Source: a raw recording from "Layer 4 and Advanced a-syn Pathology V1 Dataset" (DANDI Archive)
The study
Alpha-synuclein preformed fibrils, which seed Lewy-like aggregates, were injected into mouse primary visual cortex (V1). Neuronal calcium was then imaged in vivo, in layer 4 3-6 months after injection, and in a second mouse line at a later stage of pathology.

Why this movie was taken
It is one of many runs collected to follow neuronal activity after injection; nobody chose it for what it shows, and it may be uneventful. It is a spontaneous activity run in live Scnn1a-Cre:GCaMP8s mouse 1419, 3 months after injection; whether this mouse got fibrils or was a control is not stated. Two-photon imaging shows GCaMP8s, a calcium indicator mainly in layer 4 excitatory neurons, brighter when they fire; it does not label aggregates. Left: fluorescence, fixed contrast. Right: same field, rise above each pixel's 30th percentile in this clip (dF/F), black 0% to white +91%; falls below baseline are not shown, fine speckle is noise and embossed edges are tissue motion. The clip is a 59.6 s excerpt (raw frames 1118-1717 of 3000, 10 per s), 4 raw frames averaged per frame, about 0.4 s apart, so fast events are blurred. Frames were rigidly aligned (shifts up to 5 px) and smoothed; bleaching was not corrected. Scale not recorded; the picture may be rotated or mirrored.

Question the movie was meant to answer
Without a designated visual stimulus, which cells in this field change in calcium signal, when, how often, and do any change together?

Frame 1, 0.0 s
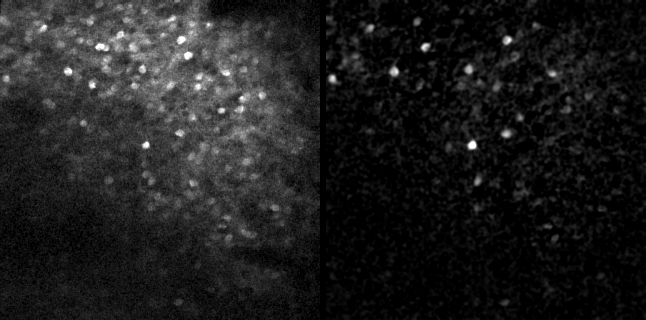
The cells filmed are mainly layer 4 excitatory neurons of primary visual cortex in a living mouse. They receive visual input from the thalamus, excite one another and pass activity largely to layer 2/3, while local inhibition, mostly unlabelled here, keeps their firing sparse. Spikes open voltage-gated calcium channels, and GCaMP8s brightens as it binds the incoming calcium. Without a designated stimulus, activity can still arise from thalamic drive, recurrent excitation and changes in arousal. In other work, alpha-synuclein aggregates disturb synapses and excitability, but no aggregates are visible here and this mouse's treatment is unknown.

The network is already sparsely active: roughly a dozen somata stand clearly above their own baselines, strongest in one neuron just below the densely labelled band. The active cells are scattered among quiet neighbours, and the neuropil between them is barely raised, which argues against a field-wide surge. Several neurons with bright raw fluorescence show little dF/F, so their brightness probably reflects indicator level or sustained calcium rather than a fresh transient. One weakly raised cell forms a ring, as expected when indicator is excluded from the nucleus. Whether the active cells started together cannot be told, because their rises preceded this frame. The dim lower region may be poorly labelled or out of the layer, so its silence is uncertain.

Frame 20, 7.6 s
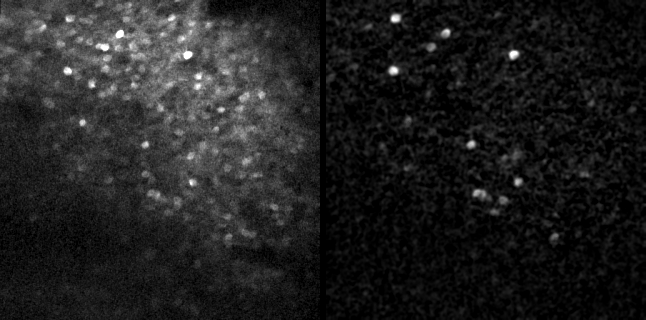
The active set turned over: most neurons raised at the start fell toward baseline by 2.4 s, as expected when firing stops, calcium is pumped out and GCaMP8s releases it. The strong cell below the densely labelled band did this, then rose again modestly by 4.0 s and by 7.6 s.

The weak ring noted earlier is a neuron that rose sharply by 4.0 s and was still raised at 7.6 s. Calcium persisting that long probably means repeated firing, since GCaMP8s decays faster after a single burst. Its soma now looks filled, probably from blur and display clipping rather than calcium entering the nucleus. A second cell in the band peaked at 4.0 s but was quiet by 5.2 s, so a shared onset did not mean shared duration.

One neuron on the band's lower edge stayed raised at every time sampled. Lower in the field, a few neighbours became active progressively from 4.0 to 7.6 s. Common input or local excitation could explain this, but one staggered episode cannot separate either from chance.

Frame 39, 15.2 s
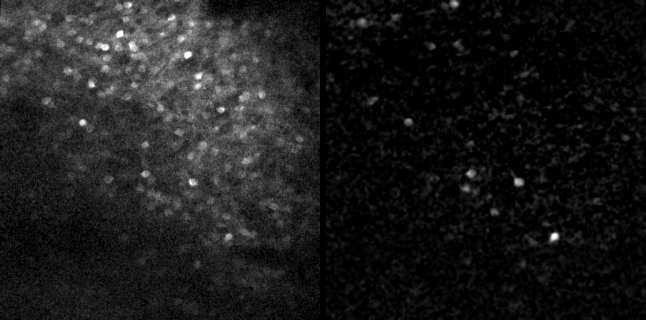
Activity keeps passing between individual neurons rather than sweeping the layer. Two upper neurons bright at 7.6 s stop at different rates: one is nearly back by 8.8 s, the other fades over about 4 s, so calcium influx probably ended sooner in the first. A third upper neuron stays strongly raised through 12.8 s and is near baseline by 15.2 s. Such persistence fits repeated spiking better than one slow indicator decay.

The lower neighbours that became active together fade by 11.2 s. A mid-field neuron instead dims, rises again at 11.2 s, then declines, suggesting a second bout of firing. Between 12.8 and 14.0 s, an adjacent pair and a strong neuron farther down rise within the same sampling gap, while a cell between them, already recovering at 12.8 s, stays raised. Shared input is possible, but one coincidence is weak evidence. Background also lifts at 10.0 and 14.0 s; weak neuropil activity or slight tissue motion could cause that.

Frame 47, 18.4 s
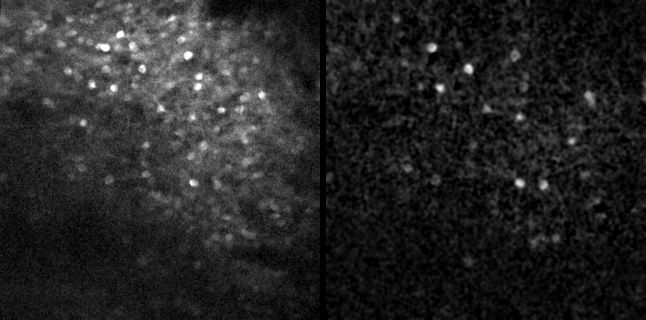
Activity moves from the lower neurons into the densely labelled band, and more cells become active close together. The lower neuron that rose at 14.0 s fades to near baseline by 18.0 s, and the adjacent pair declines too, as expected once firing slows and calcium is cleared. The mid-field neuron dips at 16.4-16.8 s, then recovers by 18.0 s, so fresh firing probably interrupted its decay.

In the band, two neighbours rise together at 15.6 s. One becomes strong and is still raised at 18.4 s, while the weaker one fades. Another band neuron peaks at 17.2 s and is largely down by 18.0 s, consistent with a brief burst.

At least five scattered neurons then rise between 17.2 and 18.0-18.4 s, and a neighbour of the mid-field cell brightens last. The labelled neuropil also lifts by 18.4 s. Shared thalamic input or an arousal change could recruit such a group, but many neighbours stay quiet and motion may contribute to the background lift.

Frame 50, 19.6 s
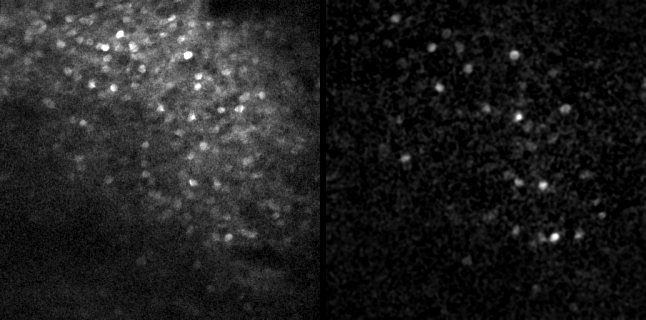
The active group is changing membership: recently recruited neurons stop while others join over the next second. In the labelled band, one strong neuron drops sharply between 18.4 and 18.8 s and then fades slowly, and two neurons on the far side of the band also decline, consistent with brief bursts ending. An upper neuron instead climbs from a faint ring to a strong signal by 19.2 s, and a band-edge neuron rises abruptly at 19.2 s and holds, implying new or continued firing.

The mid-field neuron declines while its adjacent neighbour peaks around 18.8-19.2 s and stays raised, so these neighbours overlap but do not share one time course.

Lower down, a small cluster brightens together at 19.2 s, with one cell much stronger by 19.6 s. Shared input or local excitation could recruit it, with unequal spiking in each cell. The background lift subsides by 19.6 s while these somata stay raised, so tissue motion alone is unlikely to explain their signals.

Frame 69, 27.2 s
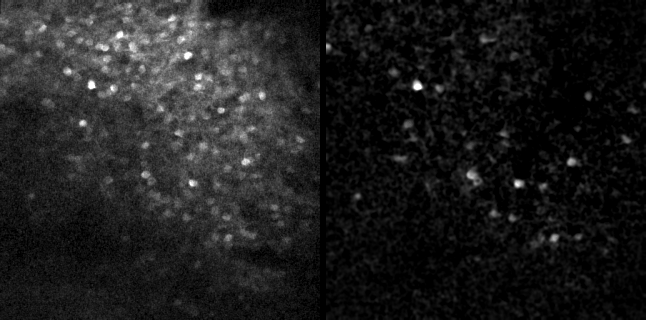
The network passes through a lull and then recruits a mostly different group. Most neurons active at 19.6 s, including the strong one below the labelled band, are near baseline by 23.2 s. In the lower cluster, the strongest cell stays high through 22.0 s after its companions fade, consistent with longer firing rather than one shared burst.

Between 23.2 and 24.8 s the mid-field neuron brightens again, alongside at least two previously quiet cells, one beside it and one farther down. The mid-field cell's repeated episodes suggest it is readily recruited, but its former partner rises only weakly this time, so their pairing is loose.

Two neighbours at the band edge overlap at 20.8 s and again, strongly, at 26.0 s. One stays raised between and falls by 27.2 s; the other dips, then persists. Shared thalamic or local input could bring them together, with each cell's firing ending separately. Nearby neuropil lifts briefly at 26.0 s, possibly local axonal and dendritic activity, though motion could contribute.

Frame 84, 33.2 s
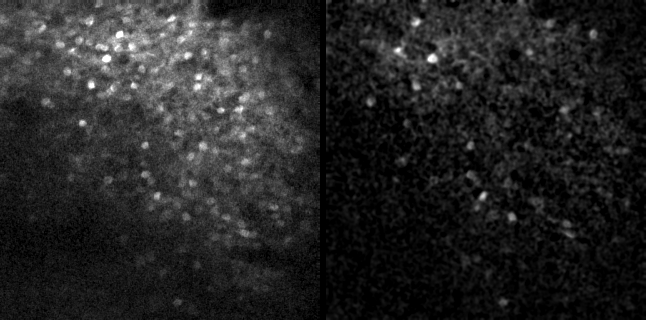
The network runs through another handoff. The mid-field group weakens by 29.6-30.0 s but does not stay silent: its repeatedly active neuron and the former partner both rise again at 30.4-30.8 s, implying renewed firing. Activity then thins, from about 16 clearly raised somata at 28 s to 6 at 32.8 s. The strong band-edge neuron stays high to 29.2 s, then keeps a smaller signal to the end. A tail that long probably means continued slower firing, since GCaMP8s should clear sooner. Nearby band cells rise around it at 28.0 s, but one peaks only near 29.2-29.6 s, so they overlap without a common time course.

A neuron deeper in the band builds weakly by 31.2 s, becomes strong by 31.6-32.0 s and is mostly down by 33.2 s, as expected of a brief burst. Then about eight somata rise within one 0.4 s gap at 33.2 s, including at least three upper band neurons, while a lower neuron weakly active since 29.2 s strengthens and the band's neuropil lifts. Shared input or an arousal change could do this. However, the fixed tissue pattern begins to change in the same frame and the brightest upper neuron dims, so a shift of the imaged plane is an equally good explanation for part of it.

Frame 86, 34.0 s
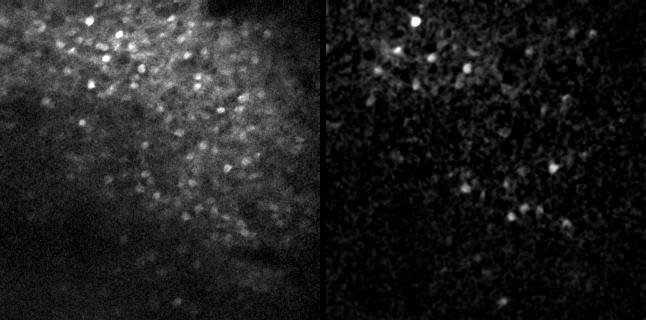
The tissue probably moves out of its earlier imaging plane as the recruitment begun by 33.2 s continues, so soma steps no longer report firing alone. By 33.6 s the fixed pattern between active somata has changed without a matching sideways shift, and the brightest upper neuron has dimmed below its own baseline. The uppermost raised band neuron grows strongly by 33.6 s and stays high; the strongest band neuron at 33.2 s holds through 33.6 s and declines by 34.0 s. Calcium or focus could produce either course. A band neuron beside it is only faint at 33.6 s and strong by 34.0 s, so these neighbours overlap without a shared onset.

Below the band, a quiet neuron becomes strong by 33.6 s and holds. One bright lower neuron loses most of its signal in the same 0.4 s, consistent with a brief burst ending or a change of plane. Several neurons around it brighten by 34.0 s, beside one that was already active.

Band neuropil, including thin processes, peaks at 33.6 s and falls by 34.0 s, when the tissue pattern also partly returns. A brief shared input could raise it, but displacement is at least as likely to contribute.

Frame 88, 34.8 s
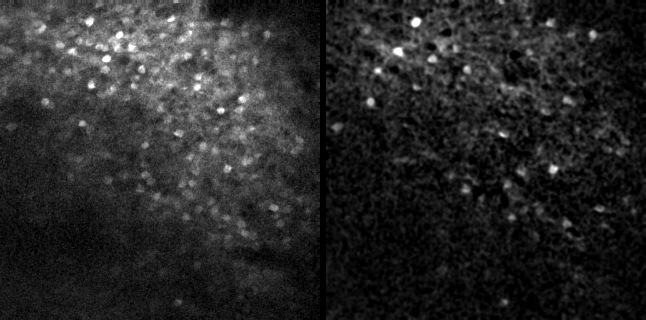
A second, broader rise reaches the network, and the labelled neuropil lifts again by 34.8 s, this time beyond the band into the mid-field. Because layer 4 neuropil contains the axons and dendrites of many labelled cells, this could be a shared thalamic or arousal-related drive. The fixed tissue pattern, however, moves away from its earlier state again in step with the lift. The dark somata in it include the brightest upper neuron, whose fluorescence has lost nearly half its contrast. Such spots are therefore better explained by cells leaving the plane than by cells not recruited.

Neurons brighten in different places: one on the band's lower edge and others on its far side rise strongly by 34.8 s, while a mid-field cell starts faintly at 34.4 s and strengthens, though its lopsided shape makes a motion contribution possible. One band neuron dips at 34.4 s and rebounds; renewed firing or unsteady focus could cause this.

The uppermost neuron stays high, but a steady signal that began with the plane change need not mean steady spiking. The one below the band also remains raised. The lower group fades as the wider rise begins, suggesting its input ended separately.

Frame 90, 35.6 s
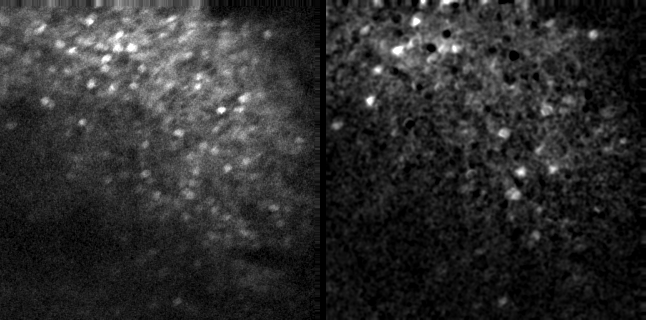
The neuropil rise broadens across the band and mid-field by 35.6 s, but tissue movement clearly complicates it: somata are smeared along one direction, and the fixed tissue pattern remains far from its state before 33.2 s. The mouse may have moved, which in other work often accompanies arousal and wider cortical activation, but behaviour is not shown here. The lift is therefore only tentative evidence of shared drive.

Some individual somata are more convincing. The mid-field cell that was lopsided at 34.8 s becomes rounded and filled by 35.6 s, strengthening the case for real calcium entry. Below it, one neuron brightens from a weak signal, and a close pair emerges after a diffuse rise at 35.2 s. Two band neurons fade over the same interval as another nearby strengthens, so membership still turns over. The neuron below the band that was high from 33.6 s has fallen to little more than half its 34.4 s peak, as expected if its firing has slowed, while another at the band's lower edge reaches its strongest signal.

More dark soma-sized spots stand out against the lifted neuropil. At least one is a brightly labelled cell below its own baseline, so axial displacement accounts for some of them and they cannot be counted as unrecruited neurons.

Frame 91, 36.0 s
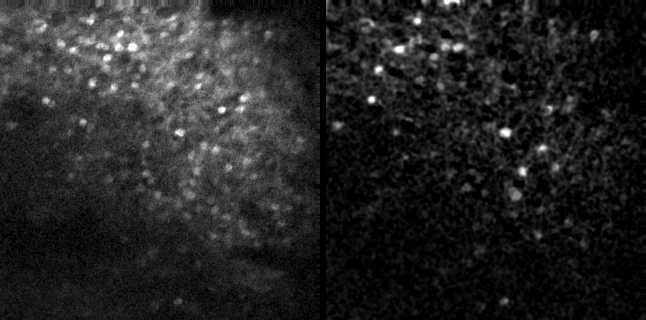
The broad neuropil rise loses nearly half its strength within 0.4 s while selected neurons stay active. The smear eases, but the fixed tissue pattern is now at its farthest from the earlier plane, so the view has sharpened onto displaced tissue rather than returned. Movement probably contributed much of the lift at 35.6 s, and the evidence for a shared wave is weaker, though a brief synaptic input ending could also contribute.

The mid-field neuron about doubles as its surroundings dim. Because this neuron was already visible in the earlier plane and jumps while the displacement changes little, fresh calcium entry is likely. A neighbour below it resolves from a streak into a compact bright soma, and the next cell down holds, but that cell was invisible before 33.2 s and may simply have come into focus. One beside it, high since 33.6 s, keeps fading, and the close pair fades too. In the densely labelled band, two adjacent somata become distinct beside a persistently strong neuron, and a third appears nearby; sharper focus may explain part of their gain. The neuron at the band's lower edge declines but remains raised.

Several dark somata persist as the lift falls, so they cannot be explained only as unrecruited cells against raised neuropil; displacement is likely involved.

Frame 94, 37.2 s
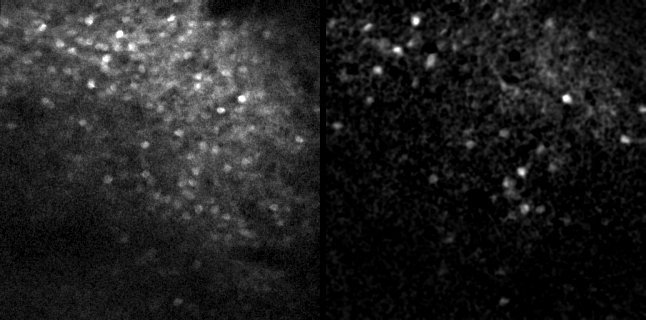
The network hands activity to a new set of neurons while several episodes end, all still seen in the displaced plane. The neuron below the band, high from 33.6 s and already declining, is faint by 37.2 s, and the mid-field neuron falls more slowly at first, then steeply after 36.4 s. The mid-field decline does not follow the tissue displacement, which persists, so it fits firing that has slowed or stopped while calcium is pumped out. The adjacent band pair also fades, but its upper neighbour and two other band cells stay raised; because they brightened as the plane changed and hold while it stays changed, sustained firing is uncertain for them.

On the far side of the band, one neuron goes from faint to strong between 36.4 and 36.8 s and holds, and another near the field's edge rises in the same gap. Lower down, two neighbours strengthen by 37.2 s, beside a cell that remains high throughout but may owe this to focus.

Band neuropil, quieter at 36.4 s, lifts modestly around the far-side neuron, and a thin process appears. Local axonal and dendritic activity is plausible, although small axial shifts could still contribute. The shared rise of the two far-side cells is one coincidence, so common input is only a guess.

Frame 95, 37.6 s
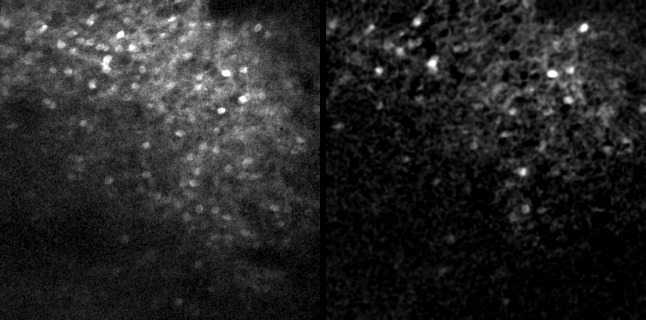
A new group on the far side of the labelled band joins abruptly as much of the lower group loses signal. Within 0.4 s, two neurons there go from near baseline to strong signals and a third, smaller one brightens beside the stronger, while the nearby neuron strong since 36.8 s drops but stays raised. The new somata are compact and bright in raw fluorescence too, so a burst of calcium entry is likely. A band neuron on the other side also strengthens.

The band neuropil lifts again, mostly around the newly active cells, as expected if local axons and dendrites share their drive. However, several somata across the field dim together, dark spots return, and one lower cell changes from filled to a ring, as a shifted optical plane could produce. Axial displacement may therefore explain part of both the recruitment and the losses. Whether the far-side cells stay raised once focus settles will be the better test of shared firing.

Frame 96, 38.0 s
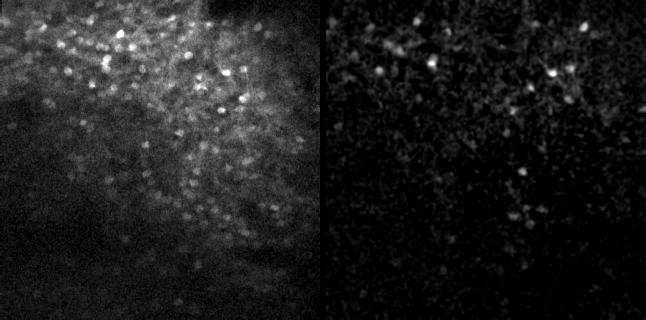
The newly recruited far-side neurons outlast the background lift: the strongest cell and its smaller neighbour stay clearly raised at 38.0 s as the lift collapses and most dark spots shrink or fade. That favours calcium entry over a gain shared with the background, but it is only a partial test. The fixed tissue pattern has moved just part of the way back, so focus has not settled, and their slightly lower signals suggest that displacement inflated the peak or that firing has slowed. Thin processes now extend obliquely from the strongest soma, probably its own dendrites filling with calcium, though crossing neurites are possible.

Two neurons between this group and the mid-field become compact and brighter, one from near background; they may be joining, or simply coming into focus. Lower down, several small somata reappear where the ring-shaped cell had stood out, so the earlier loss of that group was probably partly optical rather than silencing. The cell above them stays raised but dims. Firing in single scattered cells is better supported than a shared neuropil wave, but cells that have merely stayed bright since the plane changed at 33.2-33.6 s do not add to that support.

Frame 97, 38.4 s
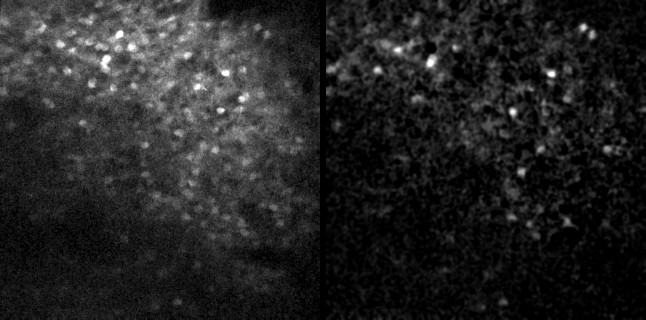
The optical plane probably shifts again as the tissue moves, so this turnover mixes real firing with displacement. Neuropil lifts broadly across the band and mid-field, dark soma-sized spots return, and a lower cell gains a dark crescent beside it, as tissue motion would produce. The fixed tissue pattern swings farther from its earlier state together with the lift, as it did 0.8 s before, which weakens any reading of the lift as shared synaptic drive.

The strongest far-side neuron and the paired band cell remain bright through the shift, supporting sustained calcium entry. The far-side neuron's smaller neighbour falls to near background, so it either fired only briefly or was carried in and out of focus. Of the two neurons between this group and the mid-field, one nearly vanishes while the other becomes strong and compact, so they do not share one time course here.

A neuron above the mid-field cell also brightens, as do one farther out and a partner beside the uppermost far-side cell. These may be new bursts, but they need to persist once focus settles.

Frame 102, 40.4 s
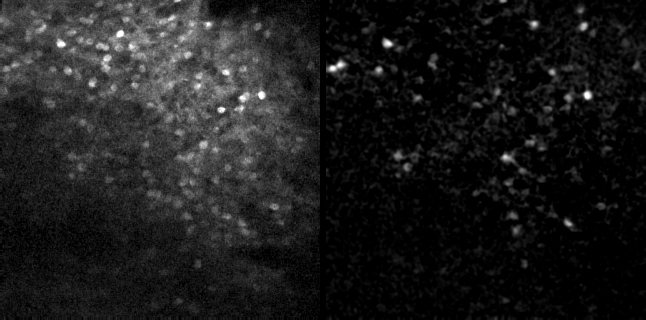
Two rounds of firing overlap here. The farther-out neuron noted at 38.4 s stays strong to 39.2 s and is gone by 40.4 s, and the lower cell beside the dark crescent is bright from 38.8 to 39.6 s and about half as bright by 40.4 s. Both rose from near baseline while the tissue was already displaced, so brief bouts of firing are likely. The compact neuron between the far-side group and mid-field instead loses most of its signal within 0.4 s as the neuropil lift collapses, so its apparent recruitment was probably partly optical. The paired band cell fades more gradually, consistent with calcium clearance.

Meanwhile a band neuron rises by 38.8 s and stays high, implying continued spiking. Around a weaker neuropil lift at 39.6 s, neurons far apart join: two beyond the band emerge and strengthen by 40.0 s, alongside an adjacent pair at the field's edge. All remain raised at 40.4 s in a quieter background. They gain while the tissue pattern starts to return toward its earlier state, so calcium entry is more likely than displacement alone, and shared input is possible. A mid-field neuron follows, strengthening by 40.4 s with an oblique process, possibly its dendrite.

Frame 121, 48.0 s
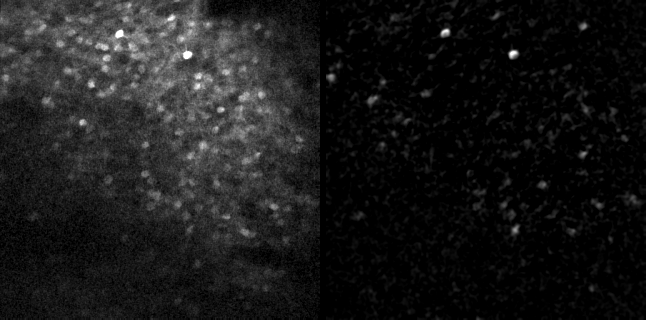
The network quiets through a series of short, separate bouts as the tissue returns most of the way to its earlier plane by about 43 s, then restarts. Several band and mid-field somata that brightened with the plane change at 33.2-33.6 s fade as it reverses, and the brightest upper neuron recovers, so part of that long elevation was probably optical. The strong far-side neuron and the edge pair outlast the earlier round, while the mid-field cell with the oblique process fades gradually to 43 s. By 41.6 s a different mid-field neuron and a lower cell have risen; both decline by 44.0 s, as expected once spiking slows and calcium is cleared. A band neuron appears by 42.8 s and another far-side cell by 44.0 s, so these peaks are staggered. By 45.6 s few cells are clearly raised.

At 46.8 s diffuse neuropil signal lifts slightly, a far-side neuron near the field's edge peaks, and about seven scattered somata begin to rise within the same 0.4 s. That is more simultaneous starts than independent cells would usually give, so brief common input is plausible. Two band neurons in this group, weak at first, are strong, filled somata by 48.0 s after the lift has gone. One also brightens in the raw fluorescence; the other is clipped there. Oblique texture at 48.0 s suggests motion, so some doubt remains.

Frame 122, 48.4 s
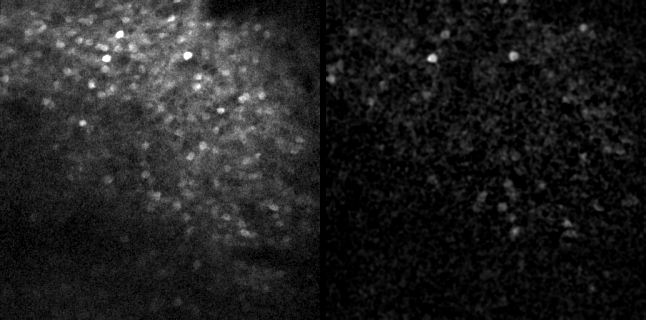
The pair of band neurons that rose together now separates, and a third neuron joins. The upper member of the pair loses most of its dF/F within 0.4 s, while its partner declines only modestly and remains strong. Their similar rise therefore did not lead to a shared time course. The first probably fired a brief burst, with calcium then clearing, while the second fired longer or took in more calcium. Close to the fading cell, a neuron near baseline at 48.0 s becomes the strongest in the field. Its soma is compact and also much brighter in raw fluorescence, so a rapid burst of calcium entry is likely. Excitation from its neighbour or common input could explain the succession, but a single sequence cannot exclude chance.

The oblique texture disappears and a faint, diffuse lift replaces it. This could be weak neuropil activity, but a tissue shift between the two frames is at least as likely, so the small changes among the lower cells remain uncertain.

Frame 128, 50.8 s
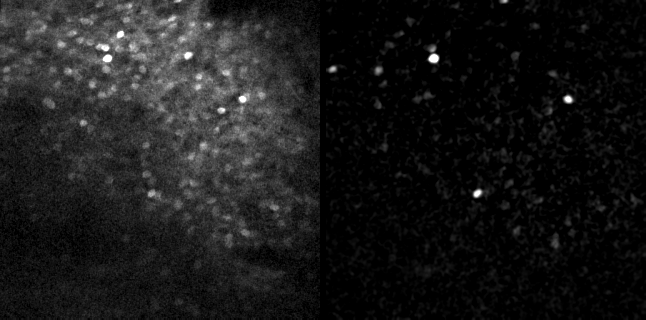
The network settles into firing by a few widely separated neurons, recruited one after another. The band neuron that became strongest at 48.4 s strengthens by 48.8 s, when a thin process, probably its dendrite, lights beside it, and stays very bright to 50.8 s. A far-side neuron is faint at 48.8 s and strong by 50.0 s, while a lower neuron goes from weak at 49.6 s to strong at 50.0 s. All three remain high, probably through continued spiking, though display clipping hides whether their calcium is already falling.

The surviving partner from the 48.0 s pair fades to a faint signal by 49.2 s, so its firing was also fairly brief. Two other lower neurons peak at 48.8 s and are largely down by 49.6-50.0 s, consistent with short bursts.

The background quiets while the three somata hold, arguing against motion or a neuropil wave as their cause. Their staggered starts give little support for one synchronous input; separate inputs or slow recurrent recruitment remain possible.

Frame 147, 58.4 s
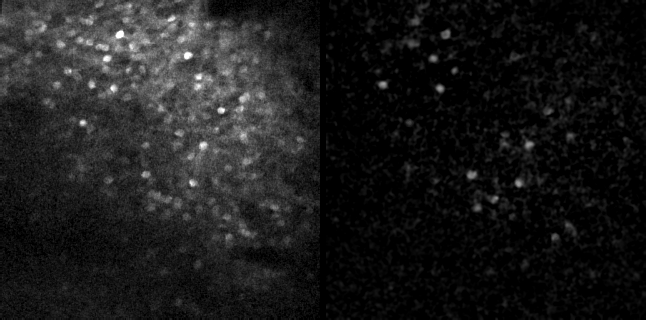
The three sustained bouts end separately, and a looser group replaces them with weaker, repeated activity. The far-side neuron fades to about half by 52.4 s and over the following seconds, and the lower neuron fades more slowly still, so firing probably tapered in both. The strong band neuron holds a high plateau to about 56 s and only then declines, which probably means continued spiking rather than one slow calcium decay.

At 53.2 s a neighbour just below it, a neuron farther along the band's lower edge, one below the band and one in the mid-field peak together. The band-edge cell then drops out, and a different cell close beside it rises at 55.6-56.0 s. The other three fall to a trough between 54.4 and 55.2 s and rise again by 55.6-56.0 s. Their repeated overlap hints at shared input, but the troughs differ, and weak background lifts at 53.2 and 56.0 s leave room for motion. The neighbour below the strong neuron and the new band-edge cell stay strong at 57.2 s as the background quiets, favouring real calcium entry.

By 58.4 s most of these cells are fading, and modest signals appear in scattered mid-field and lower neurons, one of them raised since 57.2 s. Activity continues, again without recruiting the whole field.

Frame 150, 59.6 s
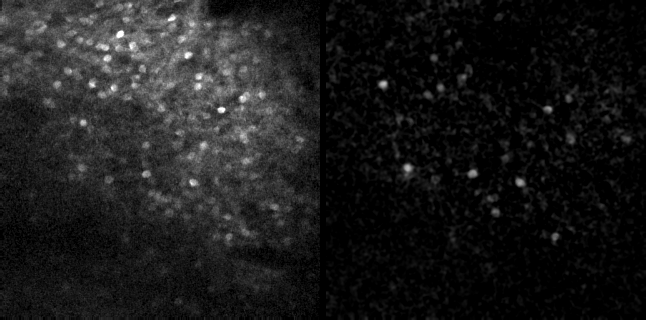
The network ends the clip as it has mostly run: a few neurons hold their activity while others drop out or join one at a time. In the sparsely labelled region below the band, a neuron goes from a diffuse patch at 59.2 s to one of the strongest somata by 59.6 s. It also brightens in raw fluorescence, so a fresh burst of calcium entry is likely, though no later frame can confirm that it lasts.

Two mid-field neurons and one at the band's lower edge stay raised throughout, probably through continued spiking. A third mid-field neuron fades steadily to near baseline and two band cells weaken, as expected when firing slows and calcium is cleared. A faint ring appears in the band at 59.2 s, probably weak cytoplasmic calcium.

With no broad neuropil lift, these staggered changes suggest separate inputs. Across the minute, some cells fired repeatedly and small groups overlapped, but firm evidence for field-wide synchrony never emerged. Nothing here can be attributed to alpha-synuclein.

